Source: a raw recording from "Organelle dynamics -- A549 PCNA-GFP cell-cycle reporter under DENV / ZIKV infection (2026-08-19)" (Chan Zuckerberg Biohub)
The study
A collection of live 3D recordings of A549 human lung adenocarcinoma cells endogenously tagged with PCNA-GFP, a cell-cycle reporter that marks S-phase replication foci. Cells were left uninfected (well B2) or infected with dengue (B3) or Zika virus (B4), both at MOI 5, with 25 fields per condition, so that organelle and cell-cycle dynamics can be compared. Seeding was 70,000 cells per well; the microscope was mantis, a correlative label-free and light-sheet system.

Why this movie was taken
It is one of the Zika fields, not chosen for its content, and may be uneventful. Left panel: PCNA-GFP fluorescence (white), the archive's projection, which may not span the cells' whole depth, reduced in size and shown at gamma 0.55; the brightest parts can saturate. Right panel: label-free phase of the same field, one plane. No channel reports which cells are infected. 67 frames, 30 min apart, 5 h to 38 h after infection; 0.227 µm per pixel. Bleaching, drift and focus are uncorrected. Fields of one well can overlap, so they are not independent replicates.

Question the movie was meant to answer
How do PCNA signal, cell division, cell shape and cell number behave over time in a Zika-exposed culture, and does this differ from uninfected or dengue-exposed wells?

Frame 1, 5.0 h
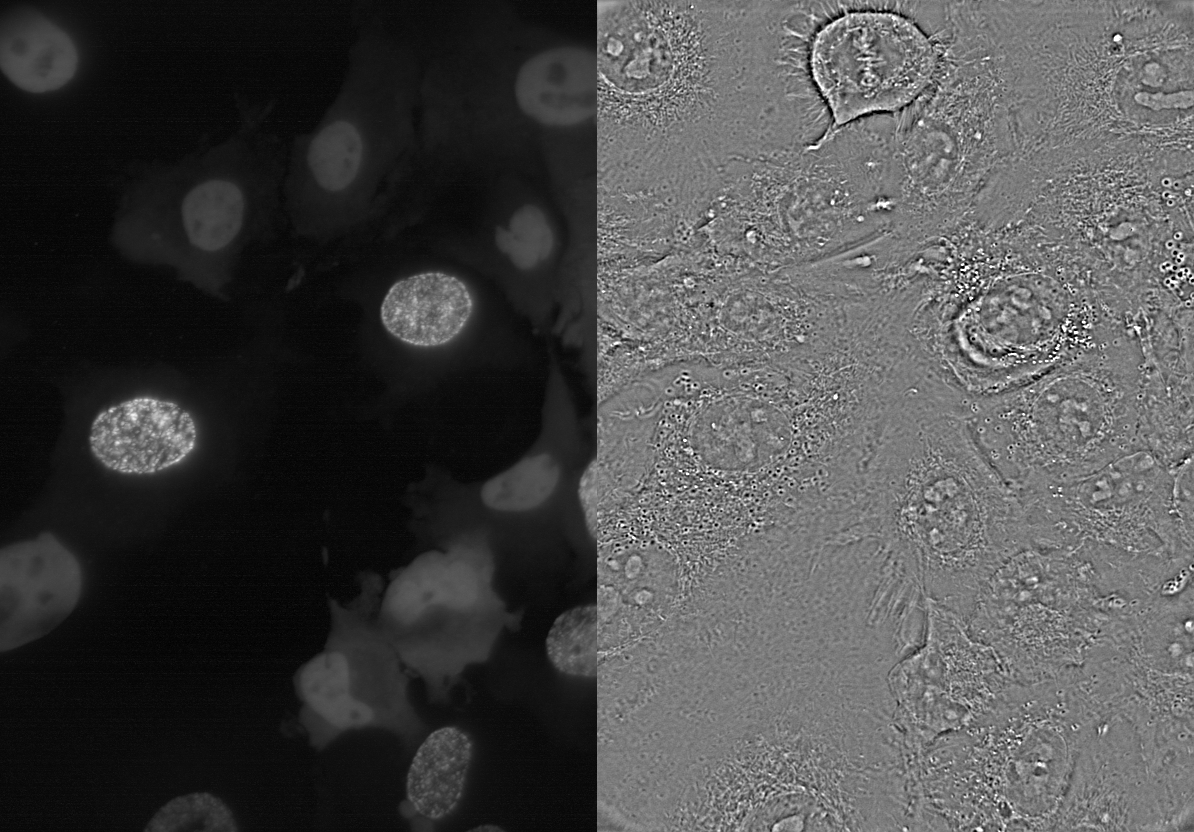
These are A549 lung adenocarcinoma cells, spread as a sparse, still-proliferating layer. PCNA is the sliding clamp that tethers DNA polymerases. It is diffuse in the nucleus in G1 and G2, gathers into foci where DNA replicates in S phase, and disperses through the cell when the nuclear envelope breaks down. Zika replicates its RNA on remodelled ER membranes in the cytoplasm, so PCNA reports the host's cycle rather than the virus. The experiment asks whether exposure alters S-phase entry, division, shape or survival.

At 5 h the culture is asynchronous and actively cycling. Two bright nuclei are packed with replication foci, many lining the nuclear rim, which suggests mid-S phase; fainter punctate nuclei lower in the field are also replicating. Smooth nuclei with dark nucleoli are in G1 or G2, which one frame cannot separate. Near the top, a rounded cell holds its chromosomes on a metaphase plate, anchored by retraction fibres. It shows almost no PCNA-GFP, as do several interphase nuclei visible in phase, so tagged protein probably varies widely between cells and fluorescence alone would undercount them.

Most cells remain flat and attached. One is crowded with vesicles or droplets, but this cannot be assigned to Zika, since infection is unmarked and still early.

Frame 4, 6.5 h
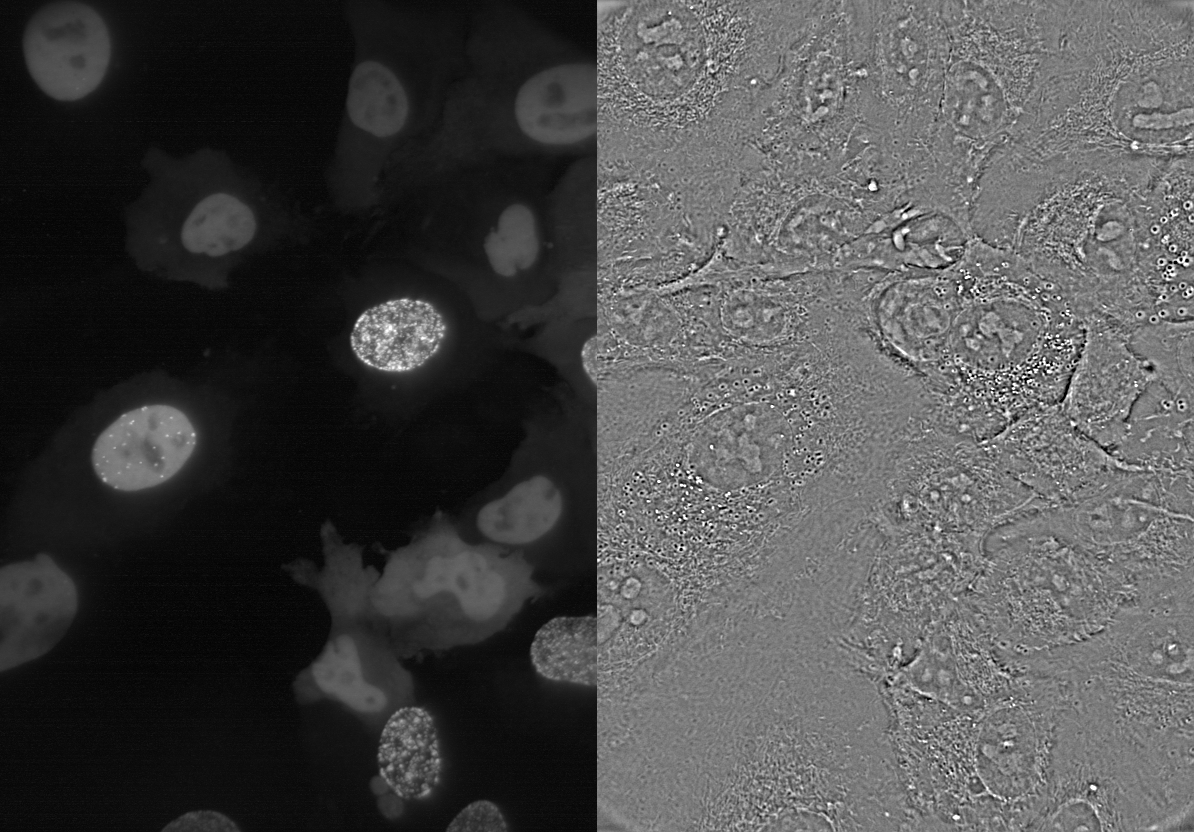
One cell is completing DNA replication. In the bright nucleus nearest the left edge, numerous PCNA foci coarsened into a few large clusters by 6.0 h, then almost all dispersed within 30 minutes, leaving scattered dots in a bright, smooth nucleoplasm. This fits late S, when clustered heterochromatic forks finish and clamps unload, and it marks entry into G2. My "mid-S" call therefore probably placed this nucleus too early. It belongs to the vesicle-crowded cell, so whatever the vesicles are, they did not stop it finishing S phase. The other bright nucleus, with sharpening foci, is still replicating.

Division also proceeds promptly. The metaphase cell had split by 5.5 h, and its daughters flattened with re-formed nuclei. A second PCNA-dim cell lost its nuclear outline, appeared as two compact daughters at 6.0 h and was respreading by 6.5 h. A neighbour rounded at 6.0 h with a band of condensed material resembling a metaphase plate, and by 6.5 h two flattening cells with a clear boundary lay in its place, so it very probably divided. Nothing yet suggests a cycle block, but infection status remains unknown.

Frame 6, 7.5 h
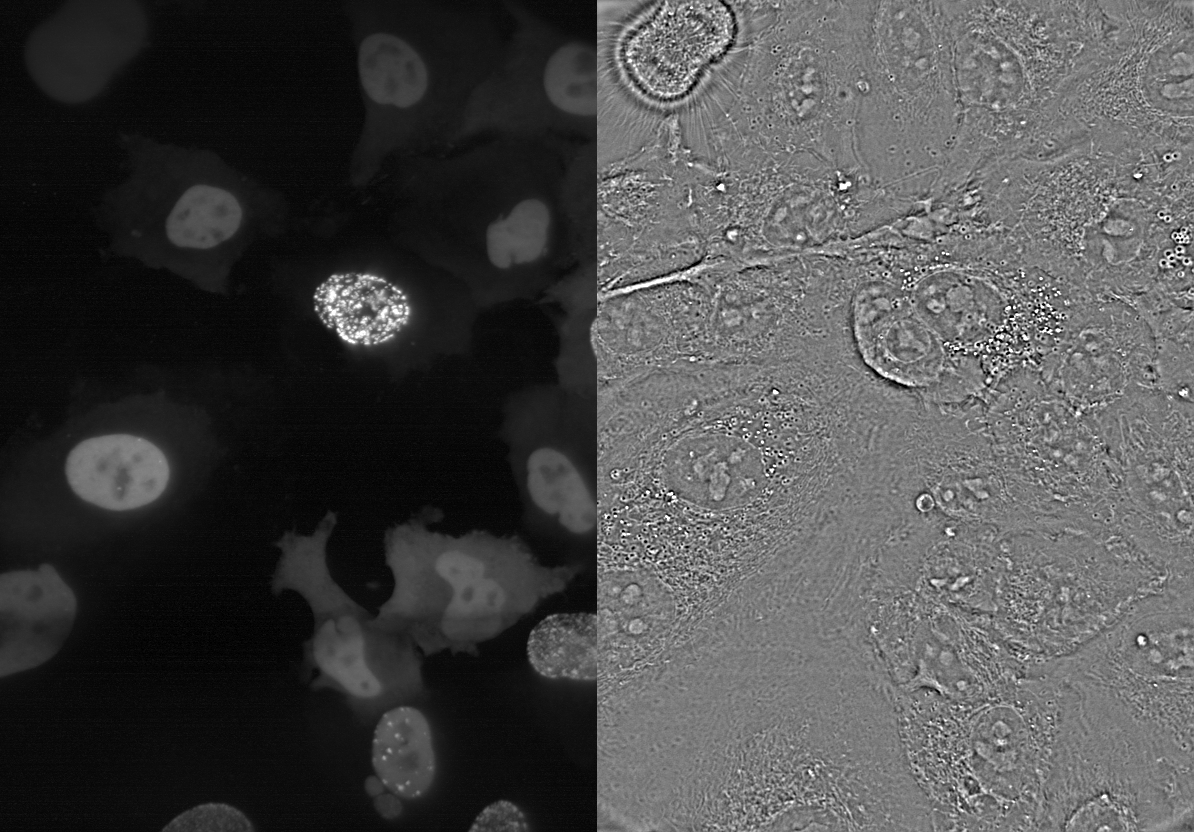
The cells keep moving through S phase, G2 and into mitosis. The large, smooth nucleus in the upper corner was still intact at 7.0 h. By 7.5 h its envelope had broken down, so PCNA-GFP spread dimly through the whole cell, which rounded up on radiating retraction fibres. This shows it had been in G2, which the first frame could not settle. Chromosome alignment is not resolved.

Replication is also advancing. The nucleus near the bottom held dense foci that coarsened by 7.0 h and were down to a few large dots by 7.5 h, so its late forks are probably finishing. The vesicle-crowded cell lost nearly all its remaining dots, supporting the earlier G2 call. The brightest nucleus still has abundant foci, now merging into larger clusters as it moves deeper into S phase.

Small PCNA-positive bodies beside the bottom nucleus are probably micronuclei, present since at least 6.5 h. They are common in cancer lines, so not evidence of Zika.

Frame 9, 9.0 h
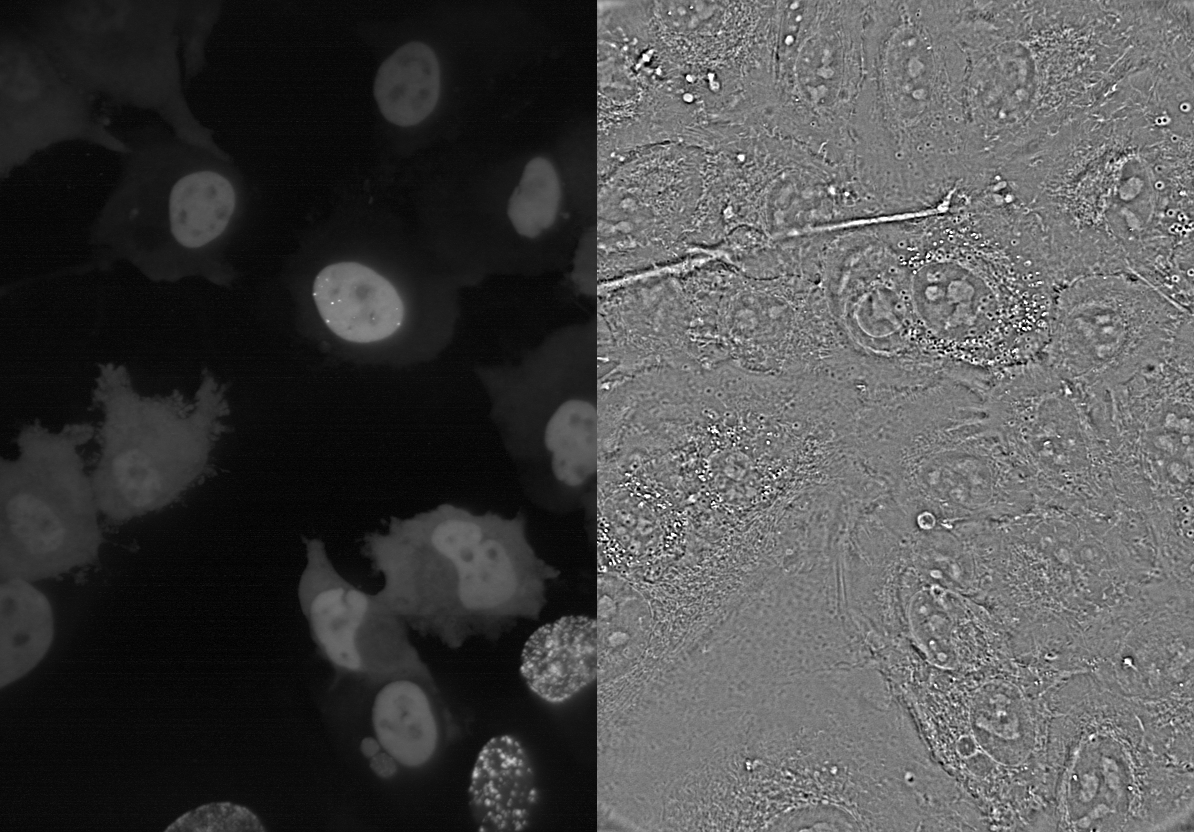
The vesicle-crowded cell has gone from G2 through mitosis, confirming the earlier G2 call. Its nucleus was intact at 8.0 h, but its nucleoli had faded, as expected when rRNA synthesis shuts down in prophase. By 8.5 h the cell was rounded, blebbing and pinching in two, and by 9.0 h two daughters were respreading with re-formed nuclei. PCNA-GFP is still largely cytoplasmic in both, so nuclear import is incomplete. Vesicles lie in both daughters, so they did not prevent cytokinesis. Only about two hours separated the loss of most foci from division, a short G2 that argues against arrest in this cell.

The brightest nucleus still held coarse clusters at 8.0 h, then lost all but a few dots by 8.5 h, the same abrupt end to S phase. The bottom nucleus cleared its last dots by 8.0 h and is now in G2, while two neighbours keep replicating with coarsening foci.

The upper-corner cell had flattened by 8.0 h, probably into two daughters; its waisted outline at 7.5 h suggests it was already dividing.

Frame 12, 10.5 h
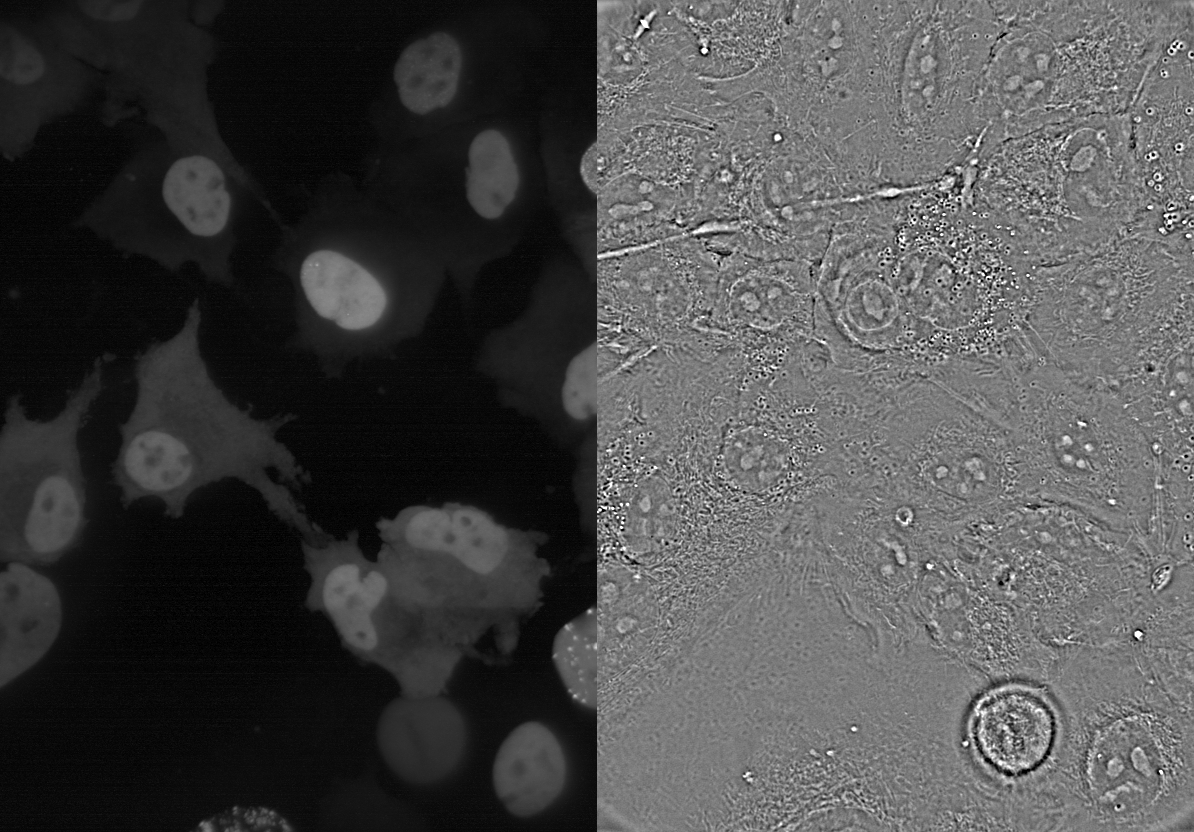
The cell with the micronuclei has entered mitosis, following its clearance of replication foci by 8.0 h with a G2 of about two hours, much like the earlier divider. At 10.0 h its nucleus still retained PCNA but looked mottled, probably from condensing chromatin, while the cell body was retracting. By 10.5 h the envelope had broken down, PCNA-GFP had spread through a rounded cell, and a faint dark band suggests chromosomes gathering at a plate. The micronuclei are no longer distinct, so whether they will rejoin the main chromosomes is unknown.

Both daughters of the vesicle-crowded cell have restored PCNA import: their nuclei now stand out from the cytoplasm, with nucleoli rebuilt, as expected in early G1. One sends a long, ragged protrusion toward the lobed-nucleus cells.

Two more nuclei near the bottom right reach the end of S phase, one nearly clear by 9.5 h, the other down to scattered dots by 10.5 h. The brightest nucleus remains undivided, about two hours after losing most foci. Cycling continues without visible arrest.

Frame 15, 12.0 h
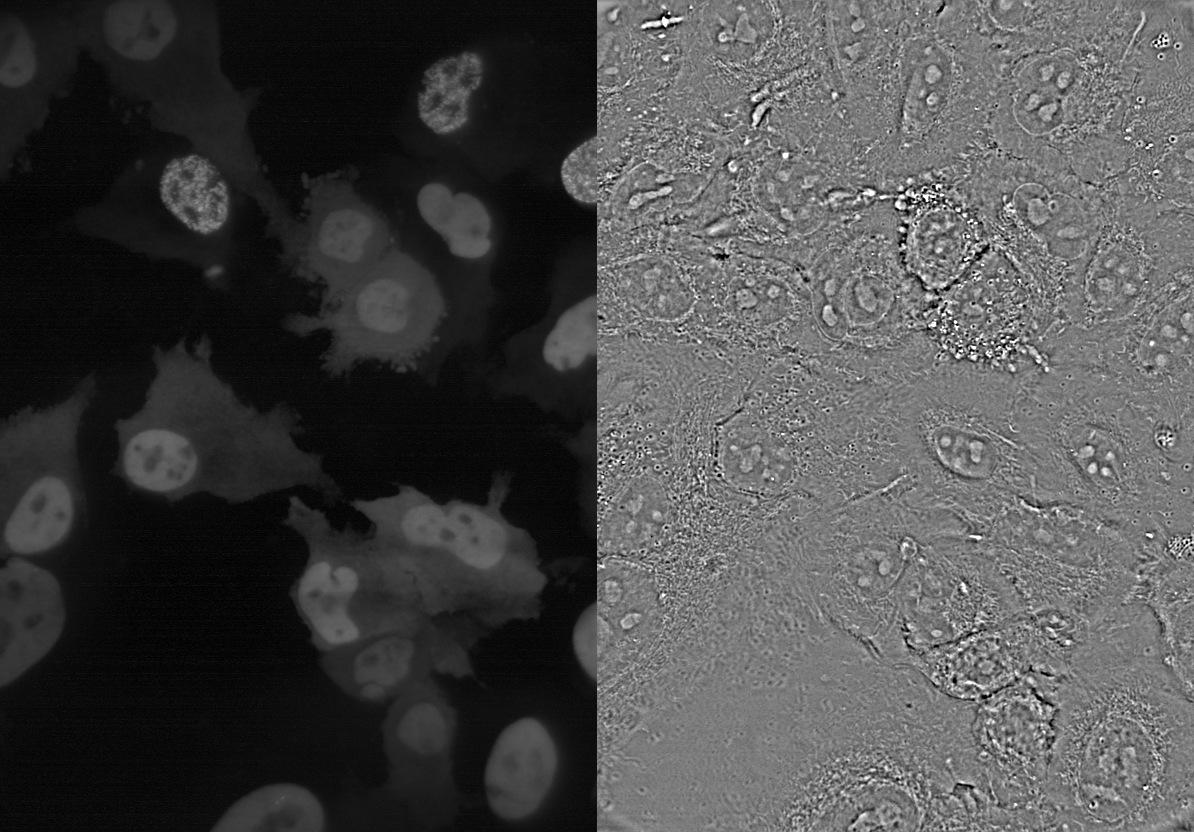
Cells are now crossing both cell-cycle boundaries: two complete mitosis and others enter S phase. The brightest nucleus lost its envelope between 10.5 and 11.0 h, releasing PCNA-GFP into a rounded cell. It had divided by 11.5 h, and by 12.0 h both daughters were respreading and re-importing PCNA into new nuclei. Its G2 lasted roughly 2 to 2.5 hours, like the other two. The micronucleated cell split by 11.0 h and rebuilt its nuclei. A small body beside one daughter nucleus may be a micronucleus, but I cannot tell whether it was inherited or newly formed.

Two smooth nuclei in the upper field filled with foci, one by 11.0 h and the other by 11.5 h, with nucleoli left dark. Many origins probably fired within minutes, loading clamps at new forks, so these cells had been in G1. At the bottom edge, another nucleus lost nearly all its coarse foci by 11.5 h, ending S phase. Zika exposure has therefore not blocked S-phase entry or division across this field, although infection of these particular cells remains unproven.

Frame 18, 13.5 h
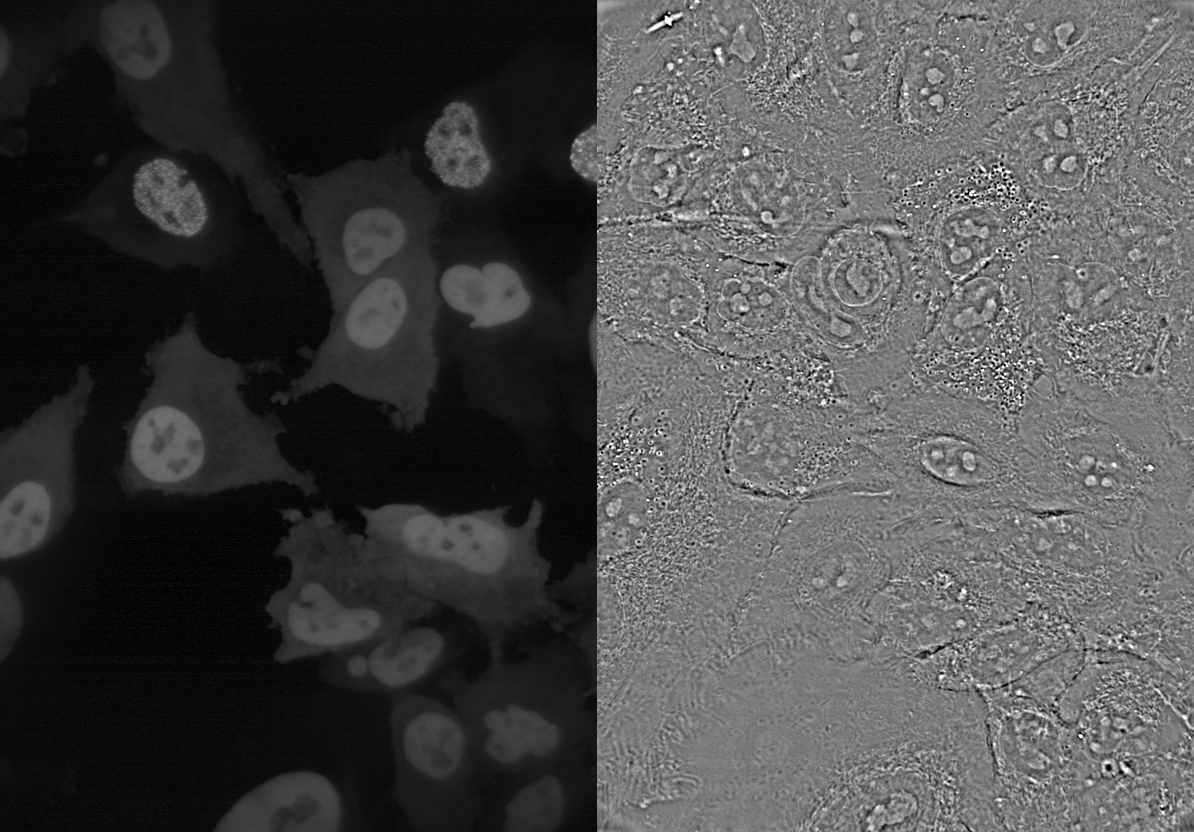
Another cell has gone through mitosis, and at speed: the smooth nucleus at the lower right lost its envelope by 12.5 h, releasing PCNA-GFP through a cell retracting on thick fibres. By 13.5 h two nuclei had re-formed. The more visible one is still lobed, probably because its envelope has just closed around chromatin that has yet to expand. This nucleus had almost cleared its foci by 9.5 h, so its G2 lasted about three hours. Its neighbour at the right edge, down to a few dots at 10.5 h, had also lost its nuclear PCNA by 12.5 h, so it too probably entered mitosis.

The brightest cell's daughters flattened and merged their nucleolar material into fewer, larger bodies, as in early G1. The small body beside the other new G1 nucleus is now clearly separate and holds PCNA, so it is probably an import-competent micronucleus.

The two upper nuclei still carry dense, fine foci after about two hours of replication, as does one at the edge. In phase, a PCNA-dim cell appears to hold a round body against a crescent nucleus, possibly a cell-in-cell. The arrangement has been visible beside the brightest cell since about 6.5 h, long before late infection, and cannot be attributed to Zika.

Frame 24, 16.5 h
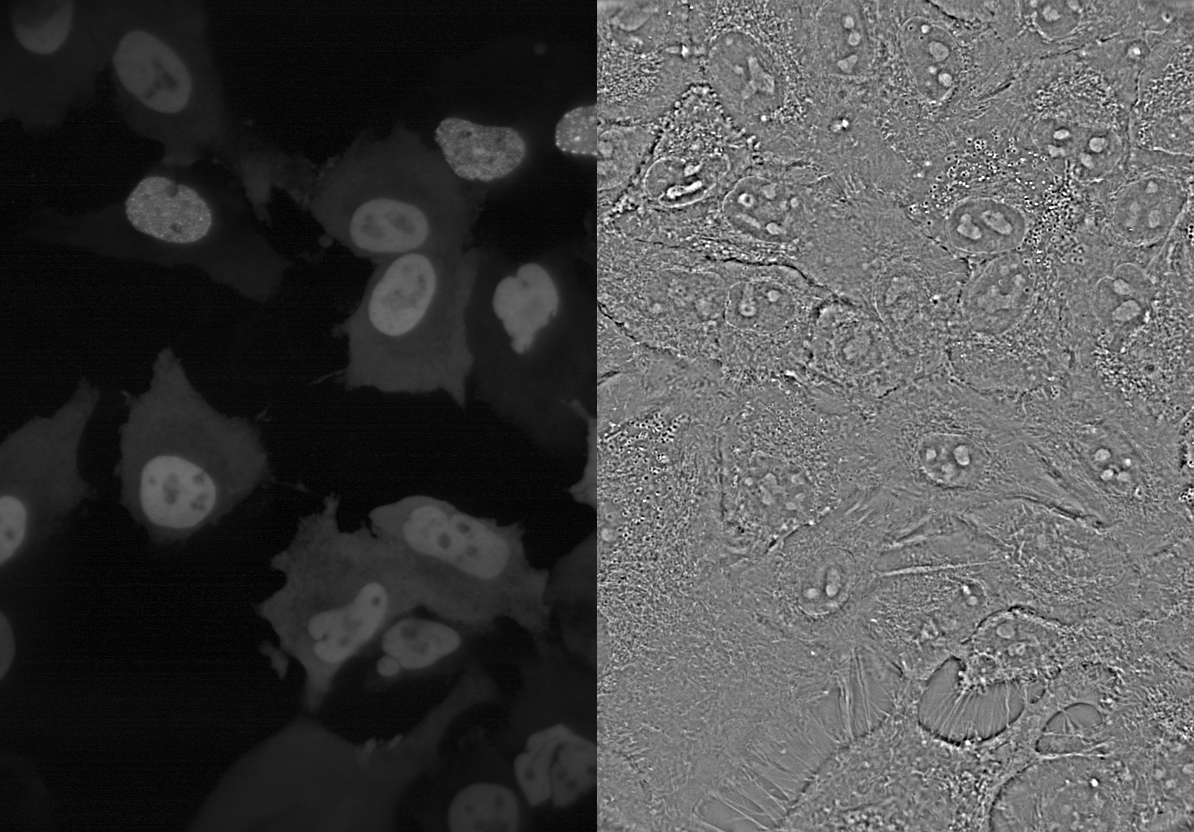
Another cell appears to be entering mitosis. The large, smooth nucleus at the bottom edge was still present, though partly out of view, at 16.0 h. By 16.5 h PCNA-GFP is diffuse through the cell body, and its margins are pulling away on many retraction fibres, opening gaps beside its neighbours. If this is the nucleus that finished S phase by 11.5 h, its G2 lasted about 5 hours, roughly twice the earlier cases. That could be ordinary variation.

The two upper nuclei keep dense foci after about five hours of replication, with no coarse late-S clusters yet.

The lower-right daughter nucleus is still lobed three hours after mitosis, so my explanation of a freshly closed envelope is insufficient; it is probably lastingly misshapen. The neighbouring micronucleus also persists.

The suspected cell-in-cell lost its round profile between 16.0 and 16.5 h, leaving two nuclei visible there. Release or simple overlap fits better than digestion. One PCNA-dim upper cell contracted from about 14.5 h, possibly stressed, but its infection status is unknown.

